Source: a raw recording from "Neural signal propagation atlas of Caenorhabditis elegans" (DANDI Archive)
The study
The authors stimulate single head neurons of C. elegans, one at a time, while imaging calcium across the head. They ask how activity passes from each neuron to the others and how this compares with the anatomical wiring.

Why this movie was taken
It is a short excerpt from one of many recordings (113 wild-type-background animals, up to 40 min each, a pulse about every 30 s) collected to build the atlas. The animal is an immobilized, awake young adult, strain AML462. Its neurons carry nuclear GCaMP6s (brighter = more calcium) and the light-activated actuator GUR-3/PRDX-2. Small spots are neuronal nuclei; much larger blobs are probably not neurons. Left: fluorescence. Right: change from the first 7 s, orange up, blue down, saturating at +/-60%, each frame averaged with the one before. The two-photon pulse, 7.3 to 7.8 s, is aimed at an unidentified neuron; a ring marks the aim from 3 s before and is red during the pulse. The clip runs 0 to 58.53 s, 118 frames, 2 volumes/s. Each frame is a maximum projection of about 25 planes, so nuclei at different depths can overlap. Motion and bleaching are uncorrected: movement gives paired orange and blue edges, and a flash only during the pulse can be laser artefact. Scale not recorded; orientation may be rotated or mirrored.

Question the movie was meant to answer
Does calcium change in the targeted neuron or in other head neurons after the pulse, and if so where, when and in which direction?

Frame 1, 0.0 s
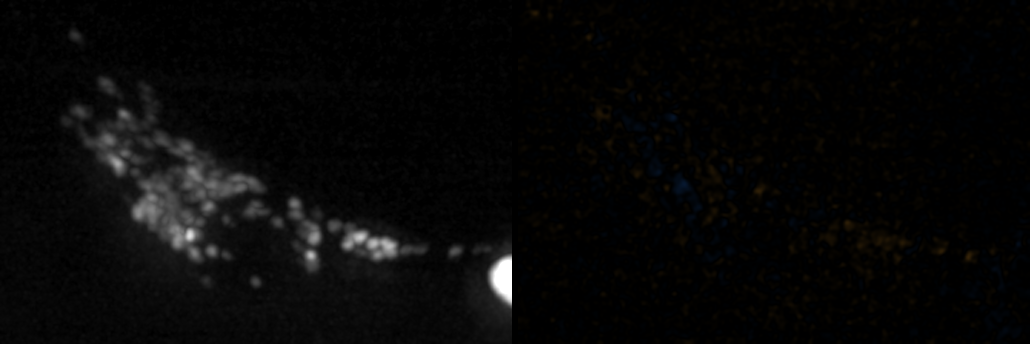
The head nervous system of an awake, immobilized worm is in its unstimulated state, with no calcium event standing out. Nuclear GCaMP6s marks the cell bodies, so axons, synapses and the nerve ring where most head neurons connect are unseen. The nuclei crowd into the head ganglia, thin toward what is probably the nose, and on the other side narrow to a compact cluster and a single file, probably the retrovesicular ganglion and the start of the ventral nerve cord. The very bright body beyond them is far too large for a neuronal nucleus and is probably not a neuron.

In worms, most neurons signal with graded voltage changes. Calcium entry drives release of transmitter and neuropeptides, while gap junctions pass current directly. Light acting through GUR-3/PRDX-2 will excite one neuron, testing whether its activity reaches others by any of these routes.

Resting brightness differs among nuclei, but this mixes calcium with reporter level and overlap in depth, so brighter cells are not necessarily more active. Relative to the first 7 s, one spot in the crowded ganglia is slightly low and the posterior cluster slightly high. These weak differences could be spontaneous activity, bleaching or slight movement, and cannot be responses because the pulse is still 7 s away.

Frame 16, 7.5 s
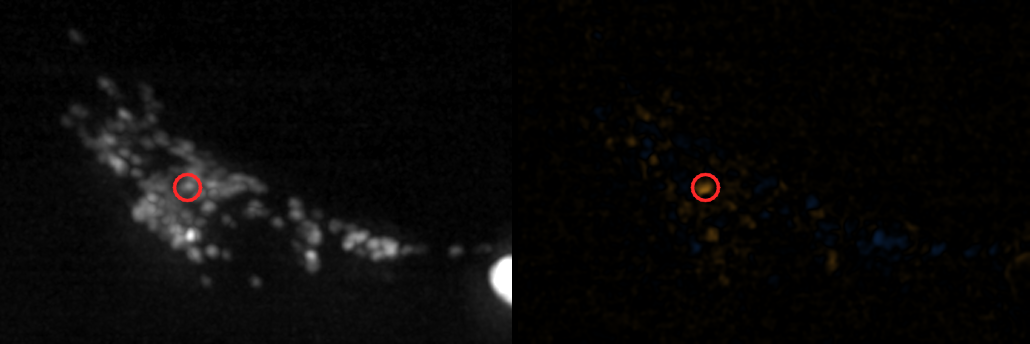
The targeted neuron, deep in the crowded head ganglia, is now being driven, and its nucleus has gone from no clear change at 6 s to about 45% above baseline in the volume taken during the pulse. GUR-3, a gustatory-receptor relative, works with the peroxiredoxin PRDX-2 to turn light, probably through hydrogen peroxide, into depolarization. Calcium should then enter through the membrane and spread into the nucleus, where GCaMP6s reports it with some delay. A rise this early could be the start of that response or stray laser light; it must outlast the pulse to count as calcium.

No other neuron shows a convincing response yet. The mixed small rises and falls across the ganglia were already present at 6 s, so they probably reflect slight changes in sampled depth or spontaneous activity. In the posterior cluster, three nuclei have slipped from about 10% above baseline to about 15% below, starting before the pulse, while a bright neighbour in the same cluster has barely changed. A fall confined to some cells does not fit bleaching or drift, so calcium is probably falling in these neurons, and the target cannot have started it.

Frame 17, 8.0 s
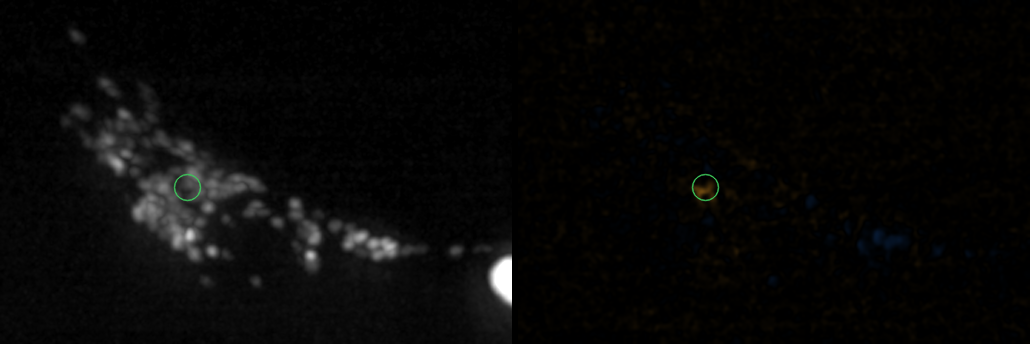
The targeted neuron has not begun a visible calcium response. In the fluorescence itself its nucleus is already back to slightly below baseline in this first volume after the pulse, although the change image, averaged with the volume before, still shows a modest rise. A signal that appears in the pulse volume alone and vanishes within half a second is far too brief for nuclear GCaMP6s to rise and clear, so it was most probably laser light. A weak rise toward the posterior side of the aim point remains and could belong to an overlapping neighbour.

No downstream neuron has visibly responded. The scattered small rises and falls elsewhere in the ganglia have mostly faded, which supports reading them as sampling noise. The three dimming nuclei of the posterior cluster continue their decline from before the pulse. Silence this early does not rule out transmission, since nuclear calcium and GCaMP6s both lag voltage and a weak graded input may take seconds to appear.

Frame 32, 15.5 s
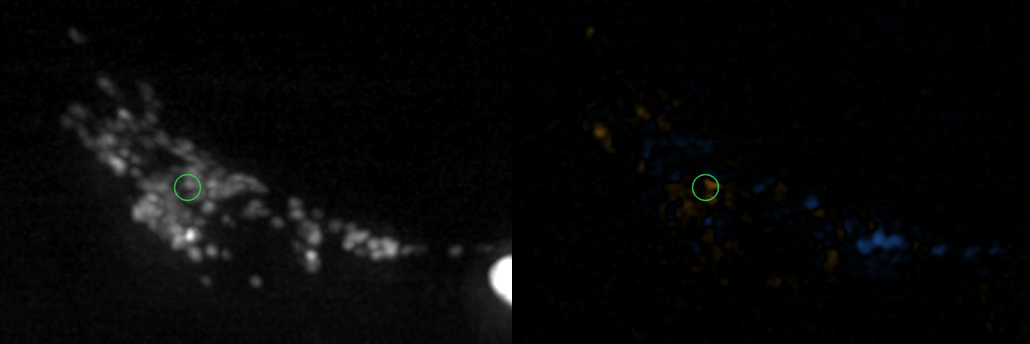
The targeted neuron shows no clear sustained calcium response. Its nucleus lies about 10 to 15% below baseline from just after the pulse until about 11 s and only returns to baseline by 14 s. The flash during the pulse was therefore probably laser light. Tissue at the posterior edge of the aim point is raised by about 25% from 8.5 s onward, and a small nucleus just posterior to it rises by 20 to 30% between 9 and 14 s and eases to about 15%. Both begin within about 2 s of the pulse and are larger than the change in most of the head, so they are weak candidate followers, though stray excitation or a small change in depth remains possible.

The clearest change is in the posterior cluster, where three adjacent nuclei keep dimming together, to about 30% below baseline; one nucleus farther forward on the same line and the first cord nucleus also fall by 20 to 25%. A bright neighbour in the same cluster hardly changes, so a shared drop in calcium is much likelier than movement or bleaching. If these are ventral cord motor neurons, they may be losing a common drive. The decline began before the pulse and does not steepen after it, so the target need not have caused it.

Anterior nuclei brighten only at 15.5 s, too recently to call a response.

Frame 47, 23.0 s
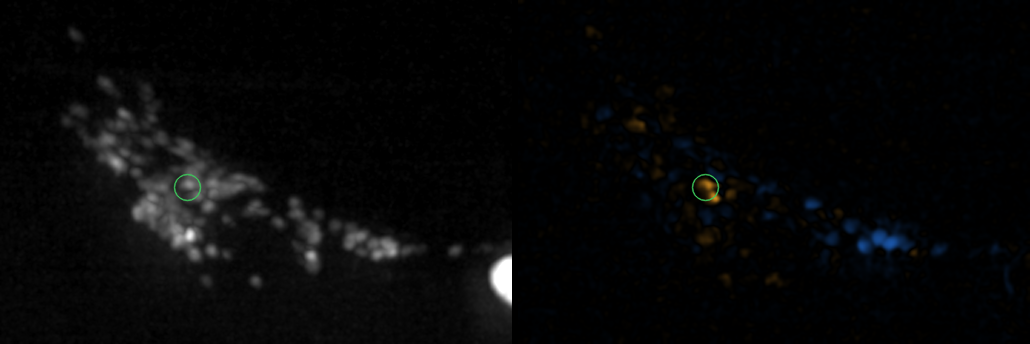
The targeted neuron, or one overlapping it in depth, is now in a real calcium rise, which changes my earlier reading of no sustained response. Its signal is about 15 to 20% above baseline from 16 to 18 s, nearly 40% by 19 s and about 50% by 20 to 23 s, when it fills most of the nucleus. A second small nucleus at its posterior edge is also up by 20 to 30%. The rise grows over several seconds with no comparable dark edge beside it, so movement alone is unlikely.

This build-up starts about 8 s after the pulse, too late to be laser light. A slow start does not by itself argue against the actuator: in another animal of this dataset an aimed neuron flashed only during the pulse and then climbed for more than 10 s. Slow GUR-3/PRDX-2 signalling, calcium accumulating in the nucleus, returning network input or spontaneous activity are all possible; one trial cannot separate them.

The anterior nuclei flicker between up and down, so their brightening at 15.5 s was probably a change in sampled depth. The three dimming nuclei of the posterior cluster have fallen further, to about 40% below baseline. Apart from the small adjoining nucleus, no follower stands out.

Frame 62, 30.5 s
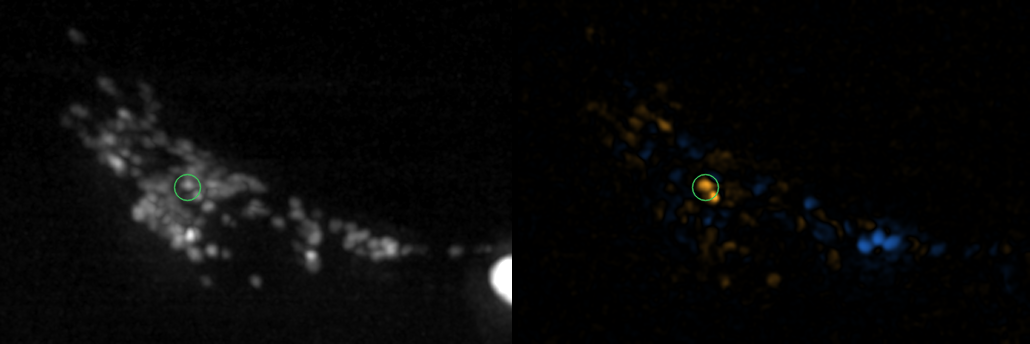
The targeted neuron, or one overlapping it, is holding a calcium plateau. Its nucleus averages 55 to 60% above baseline from 23 to 30.5 s, now over 20 s after the pulse. The brief dip at 29 s coincides with flicker in other nuclei, so a slight change in depth is likelier than real calcium loss. Holding calcium this high probably requires continued entry, through a sustained depolarization, lingering GUR-3/PRDX-2 signalling or ongoing network input; slow clearance from the nucleus could prolong it.

The small spot at its posterior edge also strengthens, to about 50%, and stays bright at 29 s when the target dims. It stands beside the target as its own rounded body, so it is a second nucleus, active alongside the target. Coupling, shared input, stray excitation by the pulse or slow spontaneous activity could all explain this, so it is only a candidate follower.

The dimming nuclei of the posterior cluster keep sinking, though more slowly, to 40 to 50% below baseline, which favours a lasting change in state over a brief inhibition. Beneath their flicker one anterior nucleus now averages about 30% above baseline, and an isolated nucleus set apart behind the ganglia about 20%, so slow rises may be starting there too.

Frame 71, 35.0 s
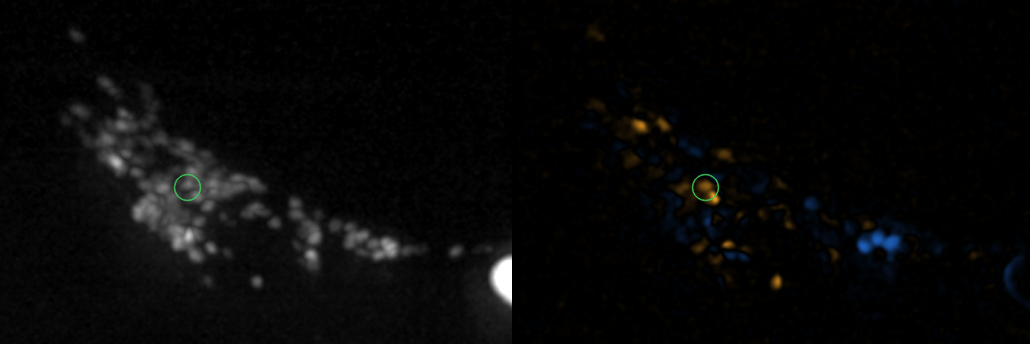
The targeted neuron, or the one overlapping it, is coming down from its calcium peak but has not returned to baseline. Its nucleus falls from about 50% above baseline at 30.5 s to 35 or 40% from 32 to 35 s. Calcium entry has probably eased so that pumps and buffering lower the level, though a small shift in depth could contribute. The small nucleus at its posterior edge meanwhile holds or still gains, at about 60%. These different time courses, in two bodies visible side by side, make two separate cells likely.

One nucleus in the anterior ganglia keeps climbing, to about 80% above baseline by 34 to 35 s, with no matching dark edge. Its average began to rise near 22 to 24 s, about 15 s after the pulse, so it could be spontaneous, or slow network or peptide signalling. Its neighbour is rising more weakly beside it.

The dimming nuclei of the posterior cluster are at half their starting brightness. The isolated nucleus steps from about 25% to 50% above baseline at 34.5 to 35 s. It lies across the head from the line leading into the ventral cord, so it is probably lateral or dorsal. Paired bright and dark edges around the gap behind the ganglia at 35 s show a brief local movement, but the step began before it.

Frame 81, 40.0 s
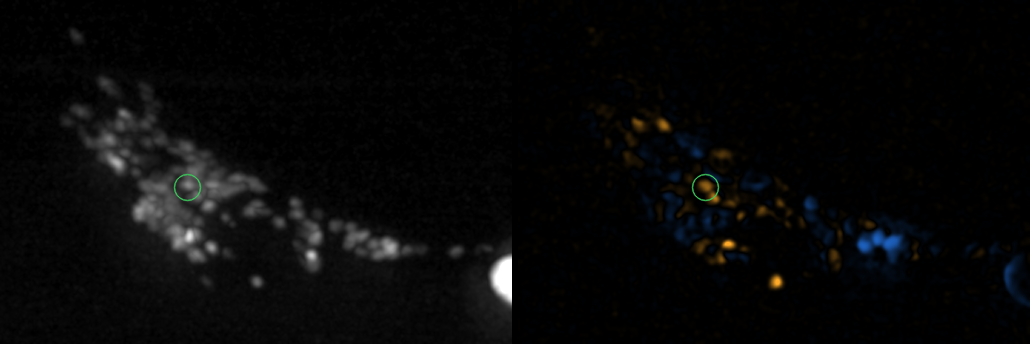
The targeted neuron, or the one overlapping it, is in the tail of its calcium rise: its nucleus averages about 30% above baseline from 36 to 39 s, half its peak, over 30 s after the pulse. This slow decline suits waning calcium entry with slow clearance from the nucleus. The brighter target at 40 s is probably not a second activation. The raised anterior nucleus dims and its neighbour brightens at that same moment, an alternation seen since before the pulse as each volume samples slightly different depths.

The small nucleus at the target's posterior edge is at its peak, 60 to 85% above baseline from 35.5 to 40 s, while the target has already fallen by half. It does swap brightness with the target from one volume to the next, but that only shows that they lie at different depths. Averaged over seconds it rises and peaks later than the target, as a separate cell driven by it, or sharing its input, might.

The anterior nucleus holds a rise of about 70%, and its neighbour has reached about 40%. The isolated nucleus stays near 50% throughout and jumps higher at 39.5 s; this late onset still fits spontaneous activity. The dimming nuclei of the posterior cluster remain at about half their starting brightness.

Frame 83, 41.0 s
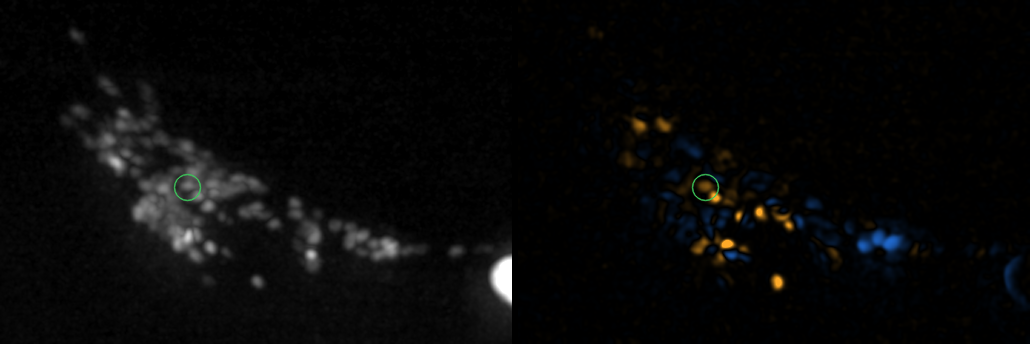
Tissue around the gap just behind the ganglia has moved, and no neuron shows a convincing new calcium event. The row of nuclei behind the target shifts by up to a third of a nucleus width, as does a nucleus at the posterior edge of the ganglia, and both brighten beside dark edges, as displaced nuclei would. The posterior cluster and the cord stay in place, and the target hardly moves. This is therefore a local pull rather than a shift of the whole head, perhaps a brief contraction of the pharynx or head muscle, though the muscle itself is unlabelled.

The targeted neuron, or the one overlapping it, stays about 30% above baseline and the small nucleus at its posterior edge about 65%, so neither has cleared its calcium more than 30 s after the pulse.

The isolated nucleus, now about 80% above baseline, moves slightly with the tissue around the gap but keeps its brightness. Both nuclei of the anterior pair stay raised, and the dimming nuclei of the posterior cluster stay low, so these slower states outlast the movement.

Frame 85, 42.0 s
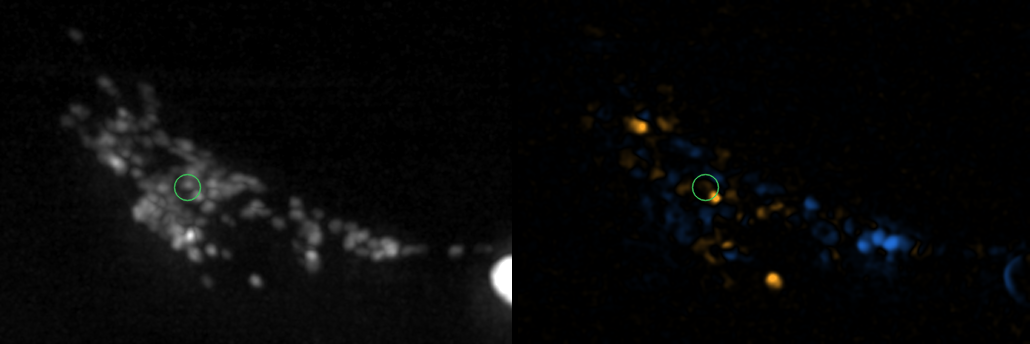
The tissue around the gap behind the ganglia is settling back, and most of the brief brightening fades with it. The row of nuclei behind the target dims sharply by 42 s, including the compact one, and the bright and dark pair at the posterior edge of the ganglia weakens at the same time. Such a joint, rapid loss fits displaced nuclei better than calcium being cleared from several neurons at once.

The targeted neuron, or the one overlapping it, dips to about 15% above baseline in this volume. The raised anterior nucleus brightens as its neighbour dims, the usual sign of a slightly different sampled depth, so the dip is not yet evidence that the calcium rise has ended; averaged over a second or two the target remains near 30%. The small nucleus at its posterior edge stays bright, at well over half above baseline.

The isolated nucleus has climbed to nearly twice its starting brightness with no dark partner, so its raised calcium is probably real. Both anterior nuclei also remain raised on average, and the dimming nuclei of the posterior cluster remain low.

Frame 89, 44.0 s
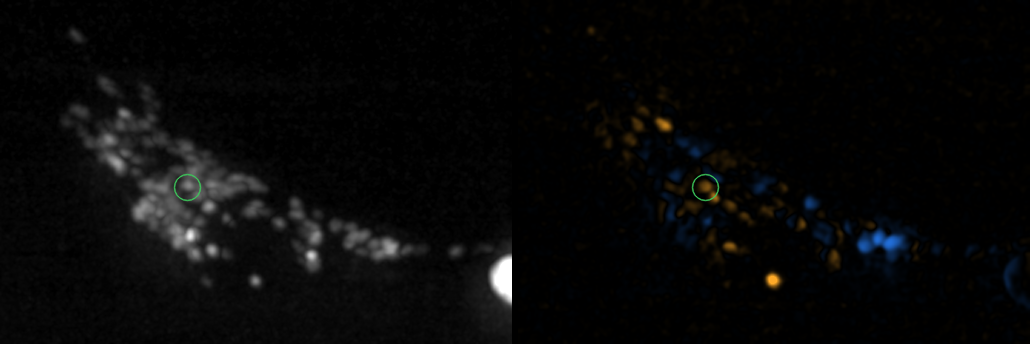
The targeted neuron, or the one overlapping it, has not finished its calcium rise: after the dip at 42 s its nucleus is back to between 30 and 45% above baseline by 43 to 44 s, and its second-by-second average is declining only slowly. The dip was probably a change in sampled depth rather than calcium clearance. As the target recovers, the small nucleus at its posterior edge looks weaker, but its average is still about 50%. The alternation fits two neighbouring nuclei at different depths, each with its own raised calcium.

The anterior pair trades brightness at the same time. This alternation has been present since before the pulse; averaged over it, both nuclei are raised by about 60%, a slow gain that neither had in the first 7 s. They may share a spontaneous or slowly transmitted drive, with no demonstrated link to the pulse.

The isolated nucleus reaches its highest level so far, about double its starting brightness, and the dimming nuclei of the posterior cluster stay low throughout. Both are steady across the flicker, which supports real calcium states.

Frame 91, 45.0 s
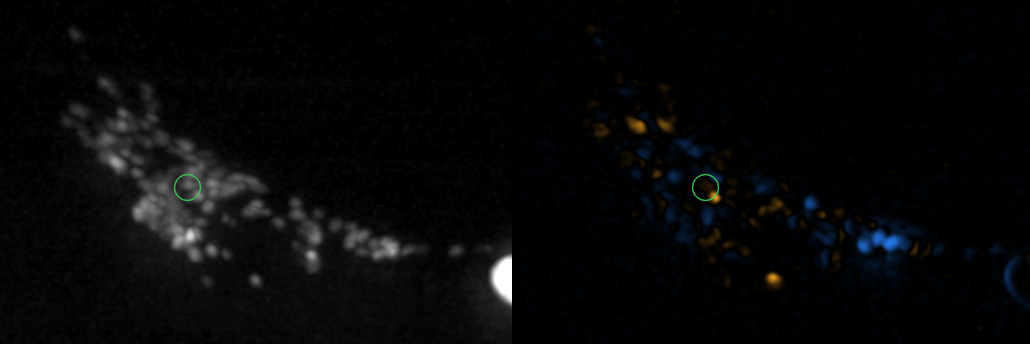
The targeted neuron, or the one overlapping it, is still in the tail of its calcium rise, and no neuron shows a convincing new event. Its nucleus drops to about 10% above baseline in this volume, and the anterior pair and the small nucleus at its posterior edge change the opposite way. This is the volume-to-volume alternation present since before the pulse, probably from slight changes in the depth sampled, and it is not evidence of body movement: the tissue does not shift sideways now as it did at 41 s. Averaged over neighbouring volumes, the target is at about 20 to 25% and the small nucleus at about 50%, so calcium is draining slowly from the first and has not cleared from the second.

The isolated nucleus falls from about double its starting brightness at 44 s to 50 to 70% above baseline, staying compact. Its calcium is therefore not a fixed plateau but waxes and wanes over seconds. The dimming nuclei of the posterior cluster remain low, still the steadiest change in the head.

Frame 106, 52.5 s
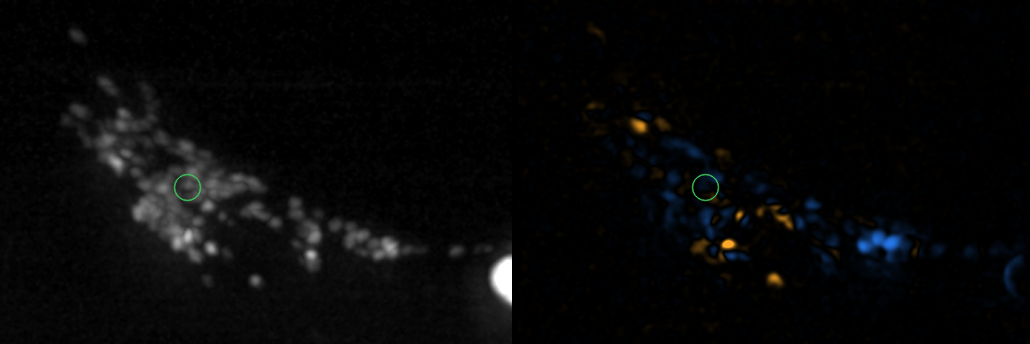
The targeted neuron, or the one overlapping it, has ended its calcium rise. Averaged over the volume-to-volume alternation, its nucleus slides from about 20% above baseline at 45 to 46 s to baseline by 50 s and slightly below it by 52.5 s. The small nucleus at its posterior edge follows later, falling from about 50% at 45 s to 20% at 48 s and near baseline at 52.5 s. Entry has probably waned so that calcium is cleared from both, the target first; the averages make a mere swap between depths unlikely.

The nucleus at the posterior edge of the ganglia gains about 15% at its peak from 46 to 51 s, a weak and possibly spontaneous rise. Its sharp brightening at 52 to 52.5 s comes as it and the row behind the target are pulled sideways in the same pattern as at 41 s, so movement exaggerates it.

Both nuclei of the anterior pair remain raised, by roughly 40 to 60% on average. The isolated nucleus stays 40 to 80% above baseline, and the dimming nuclei of the posterior cluster sink to 50 to 60% below, while their bright neighbour is almost unchanged.

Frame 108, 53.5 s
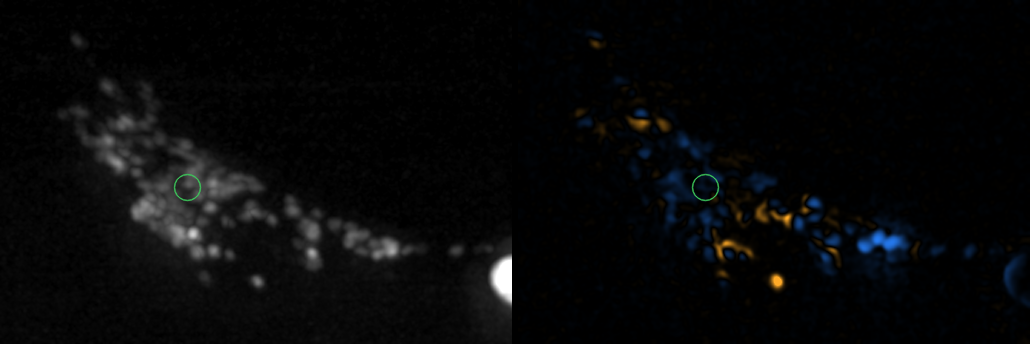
The tissue around the gap behind the ganglia is pulled inward at 53.5 s. Nuclei in front of the gap move back and those behind it move forward, by about a fifth to a half of a nucleus width, while the cord stays still. Opposite sides closing on one gap within half a second is what a brief local contraction would do, perhaps of the pharynx that probably fills it or of nearby head muscle; neither is labelled. The nucleus at the posterior edge of the ganglia turns into a bright arc around dark spots for this reason, and the row behind the target breaks up similarly. This is displacement rather than calcium clearance.

The targeted neuron, or the one overlapping it, shows no returning calcium rise. Its nucleus stays near or slightly below baseline through the movement, and the last signal at its posterior edge is within about 10% of baseline. A change in depth could still hide a weak remainder.

The isolated nucleus moves too, but stays compact and brightens again to about double its starting level, so its high calcium remains credible. The dimming nuclei of the posterior cluster stay low. Neither has a demonstrated link to the pulse.

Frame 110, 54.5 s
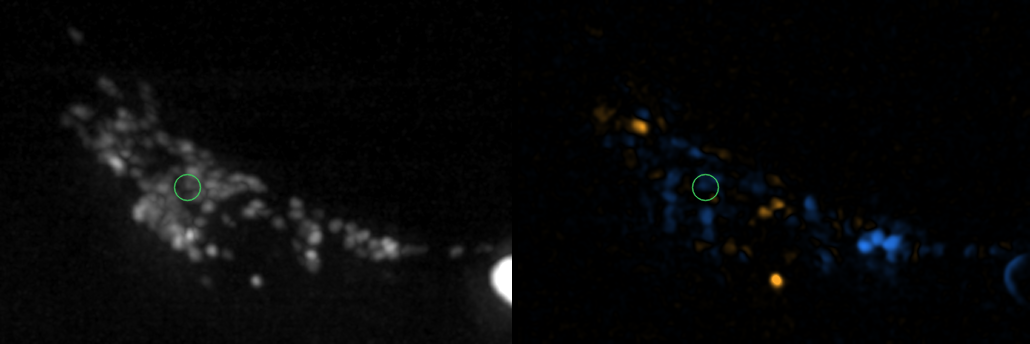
The tissue around the gap relaxes back within a second, so calcium can be read more reliably. As the paired edges fade, the targeted neuron, or the one overlapping it, still shows no rise: its nucleus is slightly below baseline, with only a faint spot at its posterior edge. This supports calcium having returned to rest. The head as a whole is about 10% dimmer than at the start, so the small deficit is more likely bleaching or depth than inhibition.

The nucleus at the posterior edge of the ganglia, which looked strongly raised at 52.5 s, is left with only weak patches, so that brightening was largely displacement. In the row behind the target, two compact nuclei stay raised by about 40 to 50% as the edges around them shrink; they are worth watching, but not yet an event.

The isolated nucleus is at about double its starting brightness, one anterior nucleus stays well raised, and the dimming nuclei of the posterior cluster stay low. All keep their states as the tissue settles, which favours real, slow calcium differences with no demonstrated link to the pulse.

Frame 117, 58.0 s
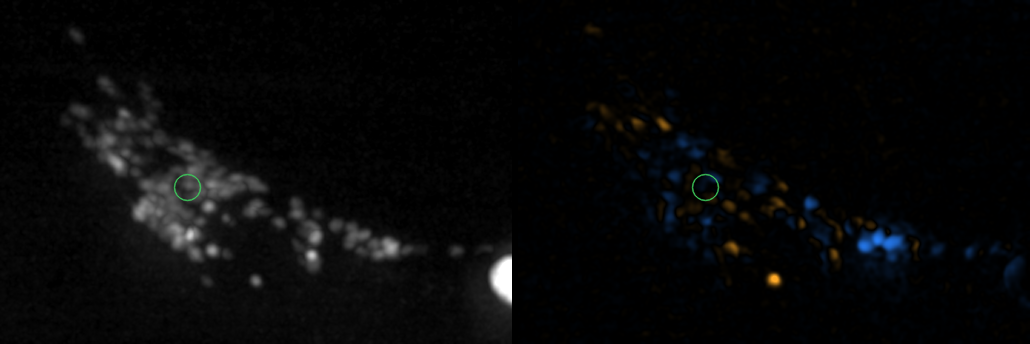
The targeted neuron, or the one overlapping it, has probably returned to resting calcium. Its nucleus stays about 15% below baseline from 54.5 to 58 s, close to the general dimming of the head, and the faint spot at its posterior edge flickers but never builds. A remainder hidden by a change in depth is now less likely.

The anterior pair trades brightness again, but that alternation has been there from the start; averaged over it, both nuclei are still about 40% above their starting level and are slowly subsiding. In the row behind the target, one compact nucleus fades to about 10% by 58 s while the other keeps a rise of about 25%, so displacement explained part of what they showed. The nucleus at the posterior edge of the ganglia is modestly raised in most volumes but splits at 56 s, leaving it unresolved.

The isolated nucleus stays high and the dimming nuclei of the posterior cluster low, now at about 60% below baseline. The target's delayed rise remains the best candidate response, and the small nucleus beside it, rising alongside and clearing later, the best candidate follower; only repeated pulses could separate slow signalling from spontaneous activity.

